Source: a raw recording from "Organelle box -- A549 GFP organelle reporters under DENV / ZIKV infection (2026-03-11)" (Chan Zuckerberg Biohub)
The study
Live human A549 lung adenocarcinoma cells, each well carrying one GFP-tagged organelle marker, were imaged in 3D every 6 hours on a spinning-disk confocal, either uninfected (two replicate wells) or infected with Dengue or Zika virus. The collection allows organelles and cell shape to be compared across these conditions.

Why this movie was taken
It is one of 17 uninfected control fields for the LAMP1 marker (wells A2 and B2); this one is from well A2. Nobody chose it for what it shows. Left: GFP-tagged LAMP1, a lysosome marker, as a maximum projection that may not span the whole cell depth, shown with gamma 0.7; the brightest parts can saturate. Right: label-free phase reconstructed from brightfield, one plane of the same field. There is no nuclear, membrane or infection channel. 0.353 µm per pixel. Four frames, at 0, 6, 12 and 18 h after the first frame; filming began a few hours after virus was added to the infected wells. Cells can move, divide or detach unseen between frames. Contrast is fixed, with no added correction for bleaching, drift or focus.

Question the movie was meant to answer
Without virus, how do the LAMP1 signal, its distribution in cells, and the cells' number, shape and arrangement compare across the 18 h?

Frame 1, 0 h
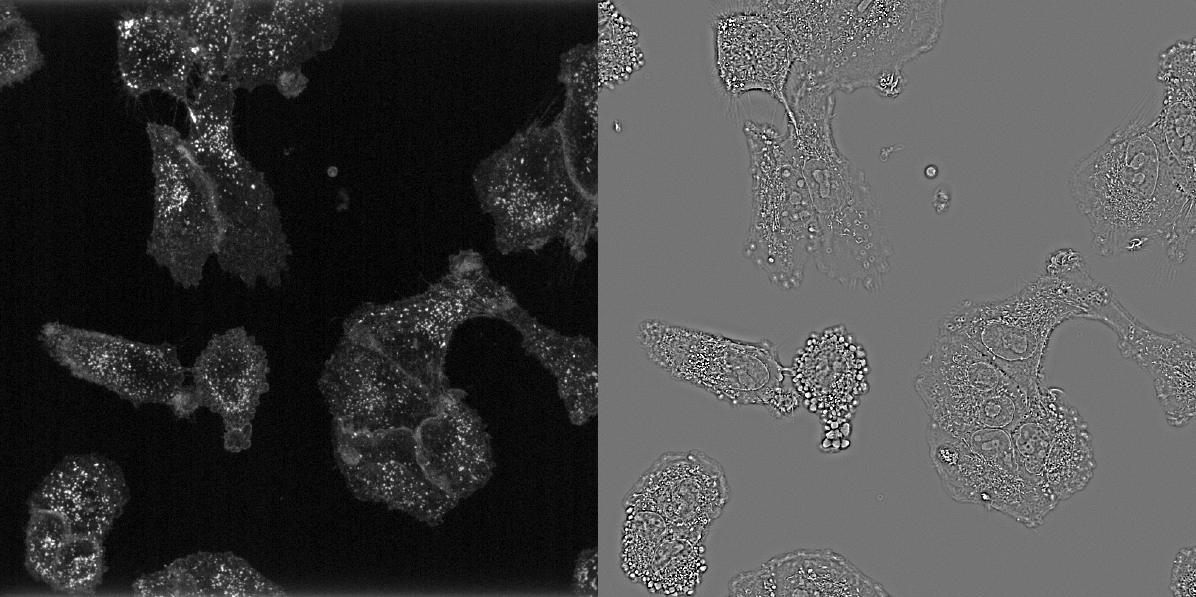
These A549 cells, derived from alveolar epithelium, carry LAMP1-GFP, a heavily glycosylated protein of the late endosome and lysosome membrane. In other cells, new LAMP1 reaches lysosomes from the Golgi directly or by way of the plasma membrane, and motors carry lysosomes along microtubules: dynein inward, kinesins outward. Position therefore tends to follow nutrient state, cell shape and polarity. Without virus, this field shows how much lysosomes and cells change over 18 h simply through growth, migration and division.

At the start the cells are sparse, in small islands with open substrate around them. Each holds many separate LAMP1 puncta, gathered beside the nucleus in some spread cells and scattered in others, while thin margins hold few. A weaker LAMP1 signal marks cell borders, fine protrusions and the cell surface, probably a plasma-membrane pool enlarged by tagging or overexpression.

Most cells are flat, with intact nuclei and nucleoli visible in phase, and one island's cells are joined to a neighbour by a narrow bridge. A few are more compact and covered in rounded blebs that LAMP1 outlines as membrane. They could be contractile, incompletely spread or stressed; one time point cannot say which, so blebbing here is not a sign of infection.

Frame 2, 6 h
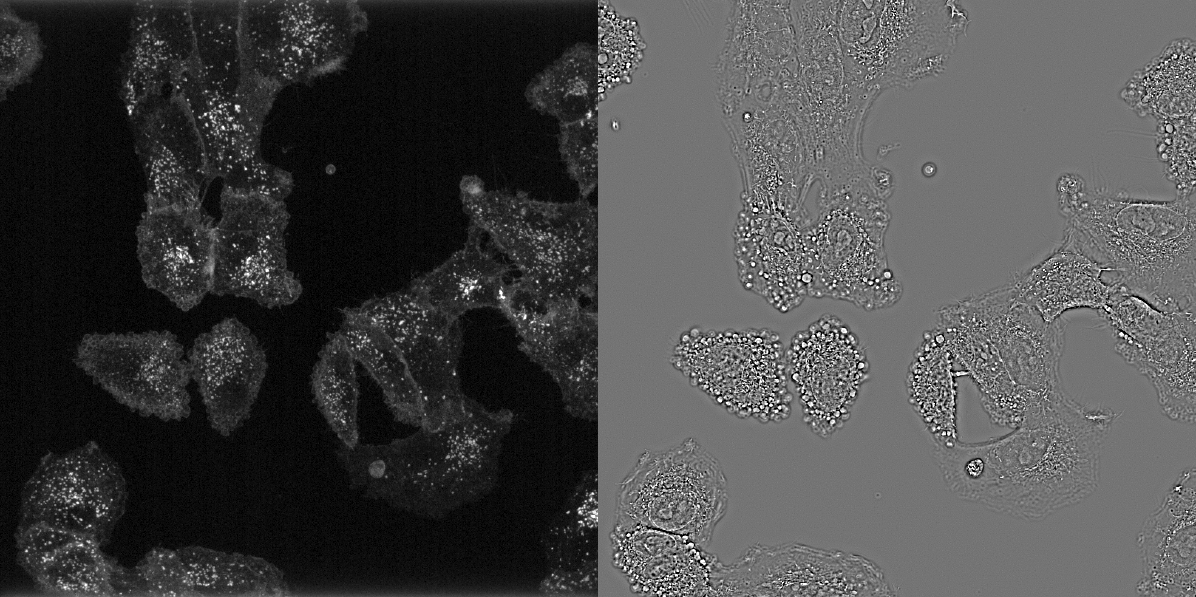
The cells have rearranged their islands while staying partly attached, so their contacts give way within hours. The curved island has opened: a slender cell, now thick and blebbed, has peeled away from its neighbour, leaving bare substrate between them, while a cell at the far end spreads a broad, thin margin. The former bridge is now occupied by a cell body, joined to the adjacent cells by fine strands, probably retraction fibres or remaining adhesions.

Lysosomes moved with these shape changes. In the bridge cell, the broadly spread cell and two blebbed cells at the lower end of the upper island, LAMP1 puncta cluster near the nucleus; elsewhere they stay scattered. Inward dynein transport could explain this, but so could cell compaction. LAMP1 per cell area is about a tenth lower as the cells cover about a fifth more substrate, so spreading may simply thin it.

Blebbing comes and goes. In the isolated pair, the elongated cell shortened and blebbed heavily, while its partner stayed blebbed, arguing against rapid death. The two blebbed cells of the upper island lie where two flat cells lay before: either those cells contracted, or these are daughters of an unseen division. In other work, myosin-driven contraction and blebbing accompany both migration and division (PMC5425256). No division is caught.

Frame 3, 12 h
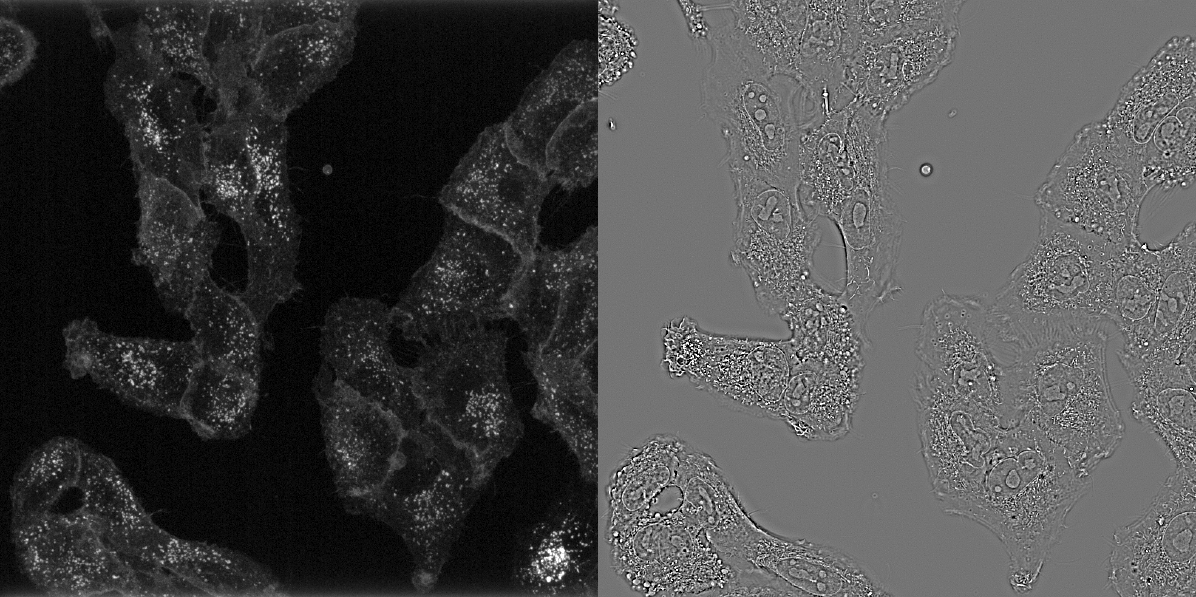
The cells have spread and re-formed contacts, so the islands are broader and more continuous. The opened part of the curved island has closed into a compact group with mostly broad, flat cells. Fine strands now span the gap to the cell above, probably retraction fibres or tethers left as the two separated. The previously isolated pair is now part of a group of three that reaches the upper island; the third cell came from that island or from a division nobody saw.

Blebbing has largely subsided in the elongated cell of the former pair, which was smooth at 0 h and heavily blebbed at 6 h. This favours a reversible contractile or poorly spread state over death. The upper island's lower part is also flatter with clear nuclei, though its cells may not be the same ones, and cells elsewhere remain blebbed.

Lysosomes remain separate puncta, tightly gathered beside some nuclei. If the cell now filling the former bridge is the same one, its tight cluster has loosened as it spread, consistent with shape-linked transport. A much brighter cell, only partly in view at 6 h, has moved farther in, suggesting variable marker expression rather than a field-wide rise; LAMP1 per cell area has in fact slipped a little further as cells spread. No mitotic cell is evident.

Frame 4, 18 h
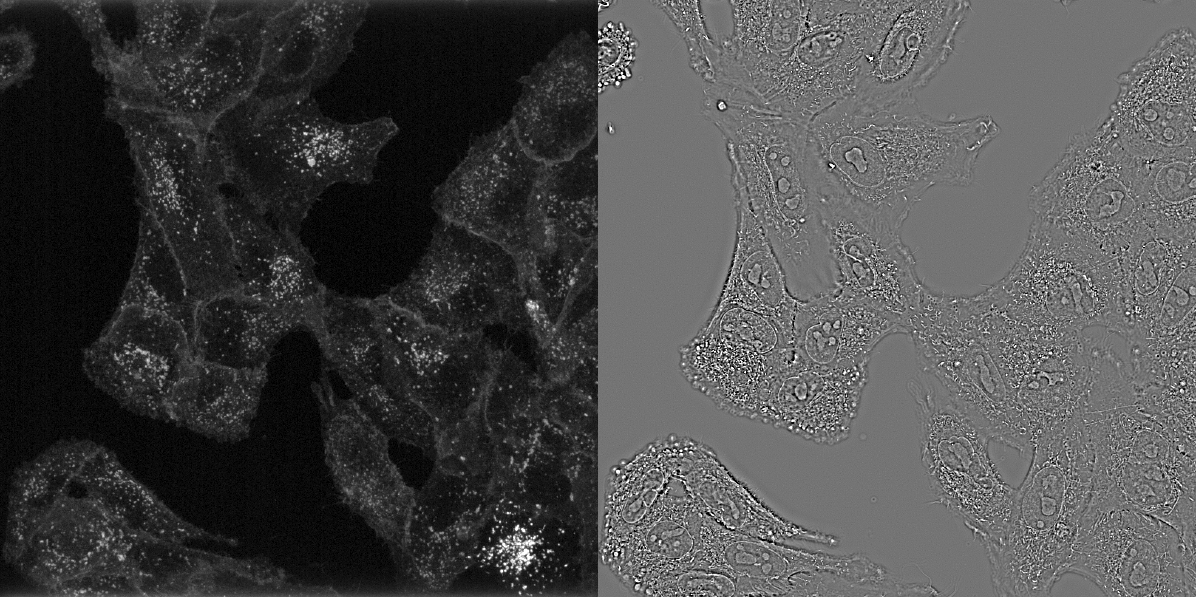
The cells have joined the upper island to the central group, turning separate islands into a more continuous, still porous sheet. A cell with a perinuclear LAMP1 cluster now spans the former gap, and flat cells have closed most of the hole inside the upper island. Two of that island's cells, recognisable by their nucleoli, moved about 20–27 µm toward the group below, so migration helped to join them. Contacts still turn over: a spindle-shaped cell is partly separated from the central group, with fine strands at its tip. The group below the upper island has drawn in its protruding end, while the neighbouring cluster sends out a long tapered process.

One upper-island cell extends a broad protrusion over open substrate, its lysosomes gathered on that side of the nucleus. Migrating cells often place the centrosome there, so dynein-driven clustering is plausible, though its direction of travel is unseen.

Blebs persist in some attached cells, again arguing against rapid death. The very bright cell sits beside dim neighbours, supporting variable expression. Elsewhere LAMP1 stays punctate, but its mean per cell area is about a quarter below 0 h while the covered area has grown by about 70%; thinning by spreading, bleaching or small focus changes could each contribute. No mitosis is evident, so division and immigration cannot be separated. Uninfected cells alone therefore vary widely in shape and lysosome position.

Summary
Uninfected A549 cells keep their lysosomes as separate, mobile organelles while they migrate, spread and remake contacts. In other cells, dynein and kinesins carry lysosomes inward and outward along microtubules, so LAMP1 position can follow cell shape and nutrition (PMC9452499).

At 0 h the cells formed sparse islands, with LAMP1 puncta scattered in many cells and a weaker pool at the surface and borders. By 6 h the central island had opened, some cells had blebbed and compacted, and several held perinuclear lysosome clusters. By 12 h cells had spread and reconnected, and one isolated cell that was smooth at 0 h and blebbed at 6 h had largely lost its blebs. By 18 h the upper and central islands had joined into a porous sheet, and a protruding cell carried its lysosomes on the protrusion side of its nucleus. Migration and spreading explain much of the rearrangement; division may have contributed, but no mitosis was seen.

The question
The movie answers partly. LAMP1 stays punctate, but its mean per cell area falls steadily, by about a quarter over 18 h; three other uninfected fields, from both wells, fall by 10–25%. Thinning as cells spread, bleaching and focus cannot be separated. Puncta become somewhat more clustered: neighbours within 5 µm rise from about 1.5 to 1.7 times the number expected for even scatter through the cells, with a similar rise in the other fields. Larger empty margins in spread cells could raise this without inward transport. A very bright cell enters at 6 h and would distort a field average. Cells cover about 37% of the field at 0 h and 64% at 18 h, and nuclei in view rise from roughly 20 to 30 by eye; division and immigration cannot be separated. Shape shifts from isolated, often compact cells to mostly flatter, joined ones. One field, 6 h gaps and an incomplete-depth projection prevent firm rates or total LAMP1 amounts.

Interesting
1. Blebbing is reversible but not simply tied to contact. Here edge blebs peak at 6 h and are fewer at 12–18 h, yet in another field of this well they roughly triple as cover grows. Local contractility or imaging stress may matter; the cause is unknown. Vary light dose and cell density, with myosin or ROCK inhibition, imaging every few minutes.

2. Lysosomes gather on one side of the nucleus in several cells, including the protruding cell at 18 h. This could reflect centrosome polarity, or nutrient depletion as the culture fills. Clustering is clear; either cause is a guess. Label centrosomes, refresh medium, and measure puncta-to-nucleus distance against local density.

3. At 6 h the broadly spread cell of the central island carries a round body about 6 µm across, dense in phase and weakly LAMP1-positive. A similar body is already in that island at 0 h, and a weak one remains at a cell border at 12 h, so it may last for hours. It could be a ruffled surface lobe, like the tufts at other cell tips, engulfed debris, or a fragment lying on top. Confidence in uptake is low. Inspect the original z-stack, then use a membrane-impermeant dye and an acidity probe.

